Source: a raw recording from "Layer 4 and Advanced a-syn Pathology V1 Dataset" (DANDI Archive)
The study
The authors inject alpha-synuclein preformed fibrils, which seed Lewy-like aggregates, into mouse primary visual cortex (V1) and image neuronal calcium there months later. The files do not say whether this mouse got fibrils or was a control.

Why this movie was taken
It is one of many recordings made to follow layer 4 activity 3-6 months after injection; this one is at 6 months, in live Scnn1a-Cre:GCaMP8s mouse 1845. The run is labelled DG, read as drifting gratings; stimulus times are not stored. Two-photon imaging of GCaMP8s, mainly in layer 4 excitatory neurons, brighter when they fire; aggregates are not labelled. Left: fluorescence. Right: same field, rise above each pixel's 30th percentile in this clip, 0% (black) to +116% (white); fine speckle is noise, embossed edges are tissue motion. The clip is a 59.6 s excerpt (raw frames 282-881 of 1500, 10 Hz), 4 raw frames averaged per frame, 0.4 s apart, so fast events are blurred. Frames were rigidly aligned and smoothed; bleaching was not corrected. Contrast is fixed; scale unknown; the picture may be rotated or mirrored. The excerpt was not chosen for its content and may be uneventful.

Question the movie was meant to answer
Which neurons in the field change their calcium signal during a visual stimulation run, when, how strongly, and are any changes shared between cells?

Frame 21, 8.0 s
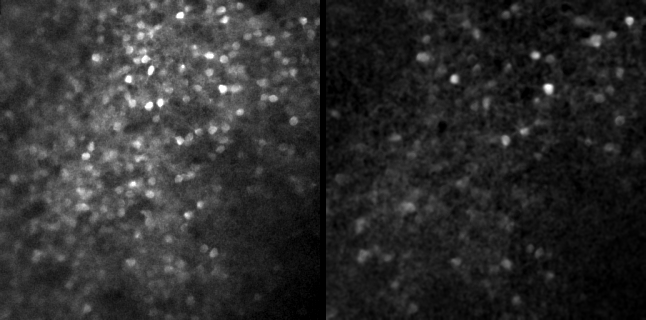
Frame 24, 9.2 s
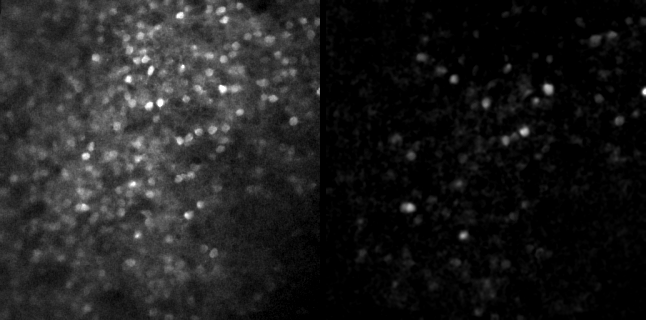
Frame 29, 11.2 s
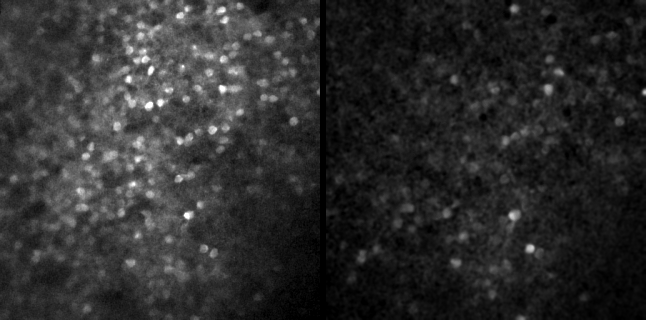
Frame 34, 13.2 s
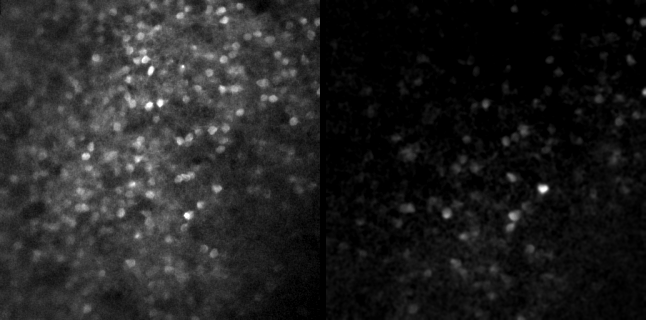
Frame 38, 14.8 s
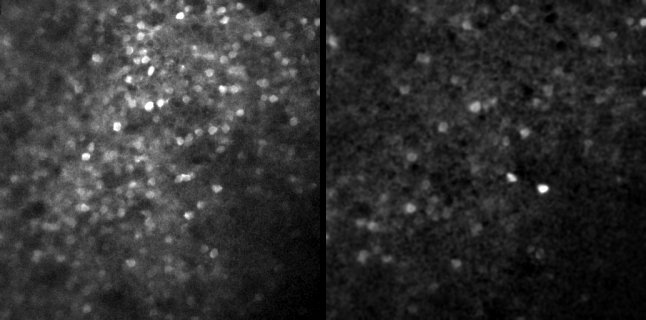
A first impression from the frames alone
Some somata repeatedly go dark while surrounding tissue is raised, and one of them is a strong responder. Seen: a soma-sized dark disc lies at about the same position as the 20.4 s dominant neuron at 4.8, 8.0, 10.0 and 32.0 s. The same place is bright at 0.0, 18.4-20.4 and 23.6 s, and again at 33.2 s, about one second after the 32.0 s dark disc. Dark discs elsewhere also recur at fixed places, for example across 31.2-32.0 s. The notes mention dark spots only as signs of displacement. Inference: recurrence at one soma across separate times suggests real pauses of a tonically active neuron, either suppression by non-preferred stimuli or inhibition, possibly with rebound at 33.2 s. A percentile baseline lifted by frequent activity would make such pauses visible. Alternative: this bright, sharp-edged cell leaves the focal plane whenever the tissue shifts. Embossed edges at 32.0 s support that for at least one event.

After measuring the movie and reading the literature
Busy neuron looks dark when it rests
One active visual-cortex neuron really does dim several times while the tissue around it stays bright, but this is most simply the cell falling back towards a low resting glow between bursts of activity, with the display's baseline turning that low into a black disc.

The dark disc is real. One bright, active soma left of centre is a black hole in the rise-above-baseline panel at all four named times, 4.8, 8.0, 10.0 and 32.0 s. In plain fluorescence it dims to 603-687 units from about 1150, at or below its own 30th percentile of 684, without vanishing.

The dimming belongs to the cell. At 32.0 s, 184 of 187 surrounds are raised and only five somata are dark; 25 bright neighbours hold at 1.01-1.14 of their median. That is against the focal-plane reading, as are small shifts, a flat depth proxy and steady soma width. One result goes the other way: distant neuropil texture predicts the trace better than chance (51% vs 21%), so shared activity and a small depth component cannot be separated.

The cause is untested, because stimulus identity, a blank period and a calcium-independent channel are missing. My reading is rest between responses. The lower end of the trace is cut short, as a floor predicts (p=0.003), yet only 5 of 13 minima reach it, and skew is unremarkable (p=0.17). I first took a low-state correlation with neuropil (0.83) as support; shuffled data give 0.85, so it is withdrawn. Suppression predicts a fall when neuropil rises: the cell falls after 7 of 14 rises, and 0 of 90 bright somata fall reliably while 26 rise. Neuropil follows a 4.0 s cycle in five of five grating runs and not in the one spontaneous run, so I infer that the surround is partly stimulus-driven while this cell is not; its own locking is weak (p=0.066). The rebound fails: the median peak after six low runs is 481, against 672 from any frame.

Could processing make it? The clipped 30th-percentile baseline makes the low black, but lows survive other baselines. Averaging four raw frames blurs onset and decay and cannot create lows of 0.8-1.6 s. Rigid alignment cannot remove depth change. The 59.6 s excerpt sets the percentile, and its end is contaminated by a plane change, so claims on dips rest on the first 44 s.

Recurrent dark somata appear in five of five other movies, convincingly in four, in other mice and without gratings; nothing ties them to fibrils. No source paper was found. The nearest opened paper, PMC7815594, already explains below-baseline calcium dips in active cells. Nothing new remains beyond one example; active suppression stays at about one in ten.

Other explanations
(1) Active suppression or pauses of tonic firing, about 13%. For: cell-specific lows while neuropil is raised; two falls from a high level (>450) after 14 neuropil rises, which plain decay also allows. Against: target falls after only 7 of 14 neuropil rises (p=0.65); among 90 bright somata 0 fall with neuropil rises at p<0.05 and 26 rise; 15 of 1,014 somata in six movies correlate below -0.2 with neuropil; target dark frames are no more frequent than chance alignment (10 vs 18 whole clip; 10 vs 11.6 in the first 110 frames). Stimulus identity is needed to exclude it.

(2) Rebound at 33.2 s, under 4%. Seen: 316 to 672 while neighbours are at 0.90. Against: peak within 2 s after six low runs is 506, 455, 444, 677, 433, 672 (median 481) against 672 from any frame.

(3) Focal-plane movement, about 10%. Against: shift at dips at most 0.25 px, shifts explain 7%; z-proxy -0.09 to +0.10 at dips where the late plane change scores 1.0; soma width 3.57 vs 3.42; neighbours do not dip. For: five components of neuropil texture >50 px away explain 51% of the trace (shift null 21%, other bright cells 36%), still 33% vs 12% after removing slow change; nearer texture gives 76%, second highest of 90. Shared activity or a small depth component cannot be told apart.

(4) Light leak, laser change, noise or display alone, about 3%. Any gain or leak rise would lift soma and surround together; the dimmest 3% of pixels follow the field with slope 0.17, not 1.

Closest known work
Nearest: PMC7815594 (opened, passages by keyword), 'Calcium Imaging and the Curse of Negativity'. Same: calcium signals of active cells can fall below a baseline that activity has lifted, and baseline choice decides how this is read; V1 is named as having tonic activity. Differs: it concerns inhibited neurons, zebrafish and simulations; here rest is favoured over inhibition. Left as new: nothing beyond one more example.

PMC6971207 (opened, passages): layer 4 V1 somatic responses reduced while neuropil responses grow for a familiar grating. Same area and layer, soma and neuropil diverging. Differs: population change across days.

PMC4537103 (opened, passages): late reactivation of V1 neurons after a flashed grating. Relevant only to the unsupported rebound.

PMC8643497 (opened, passages): fibril-seeded mice, somatosensory layer 2/3, raised activity; the retrieved passages mention no dark somata.

PMC7092962 (not opened; abstract): responsiveness and amplitude to gratings rise towards layer 4 in mouse V1, ordinary background.

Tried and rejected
Withdrawn: the low-state soma-neuropil correlation of 0.83, which is forced by the way low frames were selected, and the claim that nearly every dip reaches one level, since low runs had been chosen by a threshold; all six low-run minima are 272, 310, 272, 301, 331, 305, but 8 of 13 unselected minima are higher.
Not supported: shift, depth, width or neighbour signs of motion, with texture covariance unresolved; rebound; neuropil-locked suppression; strongly shared dark events (chi2/df 1.39).
Rejected: dark discs as purely a percentile effect. Over the whole clip a 10th-percentile baseline leaves one late frame, but that baseline is pulled down by the late plane change.
Inconclusive: 4 s locking of the target (p=0.066).

